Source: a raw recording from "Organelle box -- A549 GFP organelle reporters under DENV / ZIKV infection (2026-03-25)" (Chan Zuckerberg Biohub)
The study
Live human A549 lung adenocarcinoma cells, each well carrying one GFP-tagged organelle marker (NPM1, H2BC21, ACTB, SLC3A2 or G3BP1), were imaged in 3D every 6 h on a spinning-disk confocal under four conditions: two uninfected wells, Dengue virus and Zika virus. The collection allows organelles and cell shape to be compared over time with and without infection.

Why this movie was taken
It is one field of an uninfected control well (A2), one of 16 uninfected fields with this marker (wells A2 and B2), for comparison with 9 Dengue (C2) and 9 Zika (D2) fields. It was not chosen for what it shows and may be uneventful. Left: GFP-tagged H2BC21, marking chromatin, as a maximum projection that may not span the cells' whole depth; gamma 0.7, fixed contrast, brightest parts can saturate. Right: label-free phase, one plane, same field. 0.353 µm per pixel. Only 4 frames, at 0, 6, 12 and 18 h after the first; cells can move, divide or detach unseen between them. No correction for bleaching, drift or focus was added. No virus was given to this well.

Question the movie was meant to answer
Without virus, how do the number, position, shape and chromatin appearance of the nuclei, and the cells seen in phase, change or stay the same over 18 h?

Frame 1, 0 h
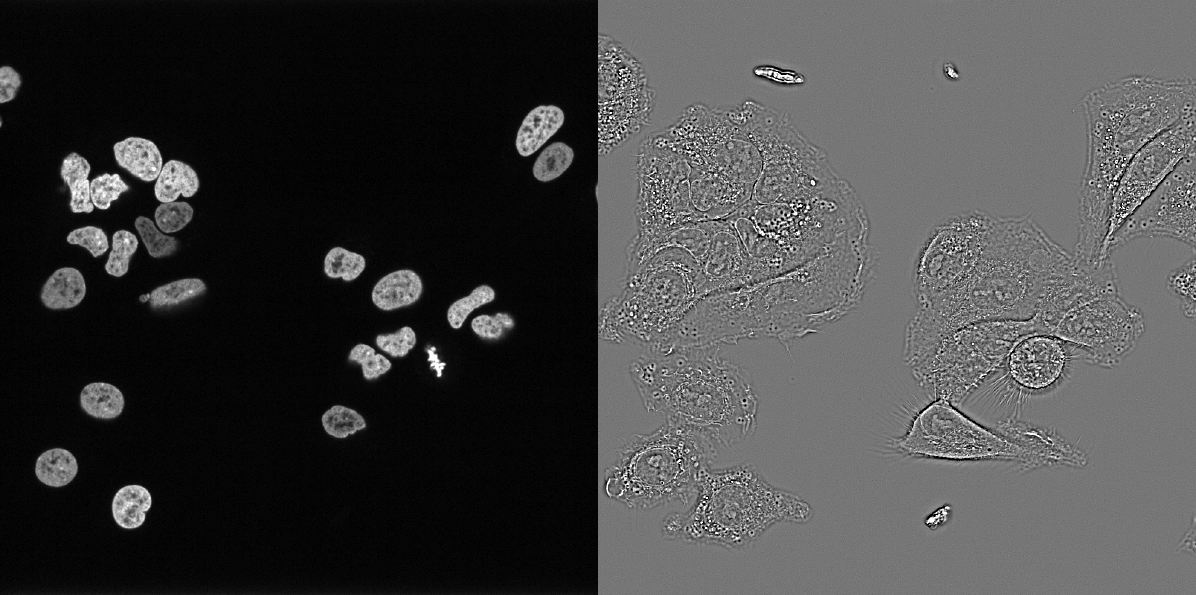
These A549 cells, a human lung adenocarcinoma line, grow as flat epithelial islands and divide about once a day in healthy culture. H2B is a core histone built into nucleosomes, so H2BC21-GFP traces the DNA: diffuse in open chromatin, brighter where it is compacted, and dim in nucleoli, which hold little nucleosomal DNA. With no virus in this well, the four time points ask how much nuclear number, shape and texture vary through growth, migration and division alone, the baseline for Dengue and Zika.

The population is alive, spread and cycling. About 25 nuclei sit in islands with bare substrate between them, leaving room to expand. Most are in interphase, with finely mottled chromatin and dark nucleolar holes. One cell is in mitosis: its chromatin is condensed into a narrow, intense, ragged bar, probably a metaphase plate seen edge-on, and in phase the same cell has rounded up, with fine retraction fibres still tethering it to the substrate.

Nuclear shape is already uneven. Several nuclei are lobed, indented or pinched, and one elongated nucleus has a small chromatin body at its tip, a bleb or micronucleus. Such irregularity is common in aneuploid cancer lines, so here it cannot be blamed on infection. H2B intensity also differs between neighbours, probably from unequal expression, DNA content or depth.

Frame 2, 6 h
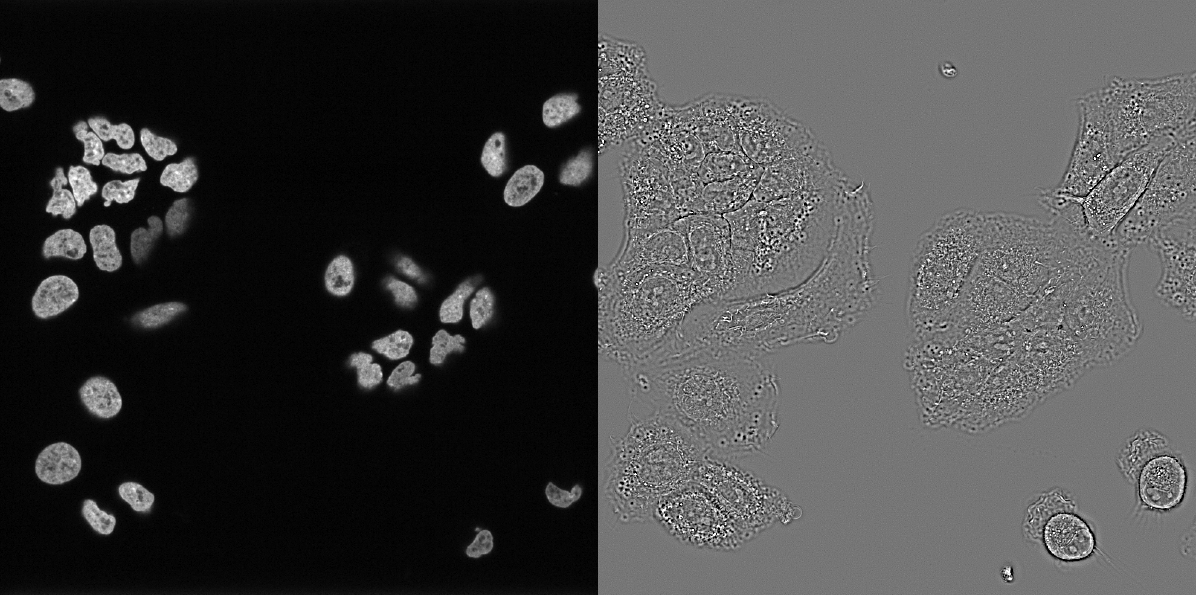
The population has grown by division: about 25 nuclei have become about 34, and none is now in mitosis. The metaphase cell has divided or left mitosis: its condensed plate and rounded body are gone, and two small, lobed, similarly dim nuclei flank its old place, probably its daughters. In the lowest cells of the left-hand group, one bean-shaped nucleus has given way to two smaller ones, each with about half its H2B signal, as expected when duplicated chromatin is shared between sisters. The larger nucleus of the upper-right pair has likewise become two, again about half each. In the upper left island, large nuclei have been replaced by more numerous, smaller, crumpled ones, which suggests several more unseen mitoses, though a 6 h gap prevents tracing every sister.

The cells also moved. The cell at the top left has joined the left island, and the central island has flattened into a smooth-edged sheet. The triangular cell below it has left its place, and two rounded, partly spread cells with indented nuclei appear on bare substrate. Their H2B signals match and together equal the triangular cell's, so they could be its daughters, though they would have crawled some 50 to 80 µm; migrants from elsewhere remain possible. New lobes show that nuclei become reshaped without virus, probably by crowding, movement and recent division. Several blurred, dimmer nuclei probably lie partly out of the imaged depth, so their dimness need not mean chromatin loss.

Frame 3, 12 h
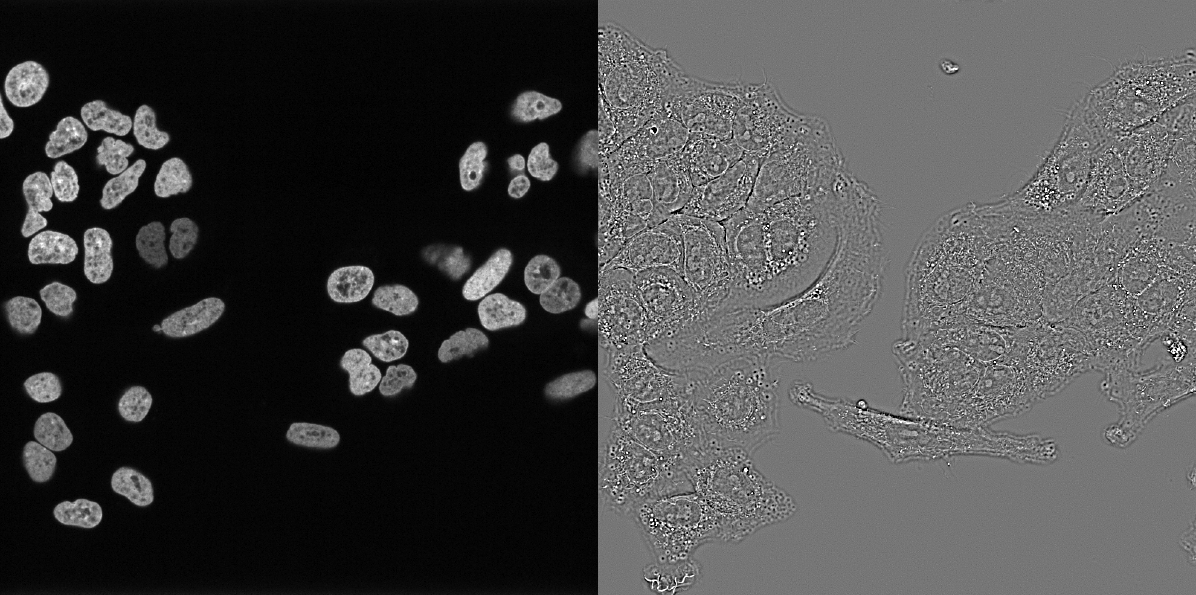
The population is still expanding, now to about 44 nuclei from about 34, though some have entered at the field edge. Three large round nuclei on the left, two in the left-hand group and one at the lower edge of the island above it, have each been replaced by two smaller ones carrying roughly half to two-thirds of the parent's H2B signal, best explained by divisions completed between frames. No mitotic figure is visible now. The central and upper-right islands have merged along a broad front into a continuous sheet, closing bare substrate by spreading and growth. The two rounded cells have left their places; a spindle-shaped cell now lies below the central island, possibly one of them respread.

Crumpled nuclei in the upper left have mostly become smoother and larger, as expected if young daughters are growing and flattening, though one remains deeply lobed. In the upper-right group, two small chromatin bodies about 6 and 8 µm across are joined by a faint bridge and together hold about three-quarters of the neighbouring nucleus's H2B signal. They are too large for typical micronuclei and are better read as one pinched, two-lobed nucleus, or less likely two small nuclei.

The two dim nuclei of the left island are now sharp yet still dim, so low H2B-GFP content probably contributes. In phase, one ring of vesicles surrounds both with no cell border between them, suggesting a binucleate cell. At the right of the merged sheet, two abutting round nuclei share a similar ring and may be a second. The elongated nucleus has brightened on sharpening, supporting a depth effect at 6 h, and shows a tip bleb like the one at 0 h.

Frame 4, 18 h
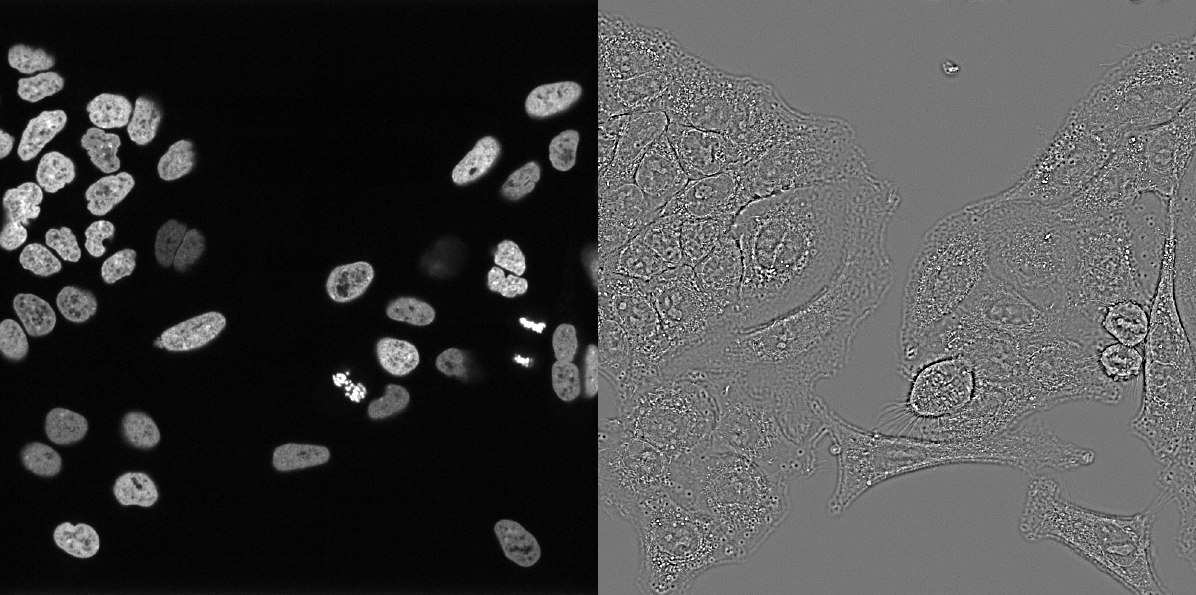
Division is still driving growth, and this time it is caught in the act. One cell at the central island's lower edge has chromatin condensed into two ragged clumps and has rounded up on retraction fibres, probably in prometaphase; it lies where a two-lobed nucleus sat in earlier frames, so a lobed shape probably did not bar entry into mitosis. Farther right, two compact, parallel chromatin bars about 13 µm apart lie in two small rounded cells with a deep furrow between them, best read as late anaphase or telophase with cytokinesis well advanced. Other divisions finished unseen. In the left island, two large nuclei have given way to four smaller ones, one C-shaped; the large round nucleus at the top left has become a close pair; and a bright pair above the telophase cells probably comes from one bright nucleus there at 12 h. The count is now about 48, including cells that moved in.

The spindle-shaped cell has broadened and now reaches the left-hand group, linking it to the central island; another spread cell now occupies bare substrate below.

The dim pair still shares one cell outline and now touches, supporting a binucleate cell. At the right, a tapering cell beside the telophase pair also holds two abutting nuclei, perhaps the pair seen at 12 h. The elongated nucleus keeps its tip bleb and has brightened further although it was already sharp at 12 h, which could reflect histone and DNA synthesis or better depth. A deeply lobed nucleus persists nearby, so such features can last for hours without virus. In the upper-right group, one smooth nucleus with nearly the same H2B signal has taken the place of the two small bodies, so the pinched nucleus probably rounded out.

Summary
A549 epithelial cells grow as islands that expand when cells divide, flatten and crawl onto free substrate. H2BC21-GFP follows their DNA through this cycle: mottled in interphase, compact in mitosis. At 0 h about 25 nuclei lay mostly in separate islands, with one probable metaphase cell rounded on retraction fibres. By 6 h that figure was gone and about 34 nuclei were present; several large nuclei had become pairs with about half the H2B signal each, and many in the upper left island were small and crumpled, consistent with unseen divisions. At 12 h there were about 44; three more large nuclei on the left had become pairs, crumpled nuclei had become smoother and larger, probably as daughters flattened, and the central and upper-right islands had merged. At 18 h about 48 were present, including a probable prometaphase and a late anaphase or telophase pair, while a spindle-shaped cell had broadened and linked the central island to the left-hand group. Near-doubling in 18 h fits roughly daily division plus some entry at the field edges. I saw no clear cell death.

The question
Partly answered. Without virus, nuclear number nearly doubled (about 25, 34, 44, 48), and cells moved, spread and joined islands. Automated counts in two other uninfected fields, one from each well, rose by a similar factor (about 1.8 to 1.9). Interphase chromatin stayed mottled with dark nucleoli, and median nuclear brightness and texture were nearly unchanged, so neither bleaching nor a population-wide chromatin change is evident; strong condensation appeared only in the mitotic cells at 0 and 18 h. Lobed, indented and blebbed nuclei occurred throughout, so these shapes alone cannot indicate Dengue or Zika infection. Six-hour gaps hide most mitoses and lineages, migration across the edges inflates or reduces counts, and limited depth affects brightness. Three fields still set no normal range; the remaining uninfected fields and the infected wells are needed.

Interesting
1. A dim nuclear pair stays together and shares one large cell outline at 12 and 18 h, and its H2B signal is about 40% lower at 18 h than at 0 h while the field as a whole did not dim. A second touching pair at the right at 12 h, perhaps the pair in a tapering cell at 18 h, looks similar. These may be binucleate cells that failed cytokinesis. Moderate confidence in binucleation. The dim pair does not divide here, but arrest would be a guess: in human fibroblasts cytokinesis failure alone did not cause G1 arrest [PMC554097]. Falling H2B-GFP expression or depth could explain the dimming. Test with a membrane marker, DNA content, p21 staining and frequent imaging.

2. The elongated nucleus in the cell curving around the left island's rim carries a tip bleb at 0, 12 and 18 h; blur hides that detail at 6 h. Stretching at the rim could herniate a weak lamina, or this could be a micronucleus. Persistence is fairly secure, cause uncertain. Its H2B signal rose by about half between 12 and 18 h, perhaps S phase. Test with lamin B1 staining, a nuclear-import reporter, a replication marker and myosin inhibition.

3. Irregular nuclei can recover or divide. Two small upper-right chromatin bodies joined by a faint bridge at 12 h are replaced at 18 h by one smooth nucleus with nearly the same H2B signal, best read as a pinched nucleus rounding out rather than micronuclei lost. The prometaphase cell lies where a two-lobed nucleus sat at earlier times. Moderate confidence, because identities rest on position and signal across 6 h gaps. Test with imaging every few minutes through full depth, plus a lamin marker.

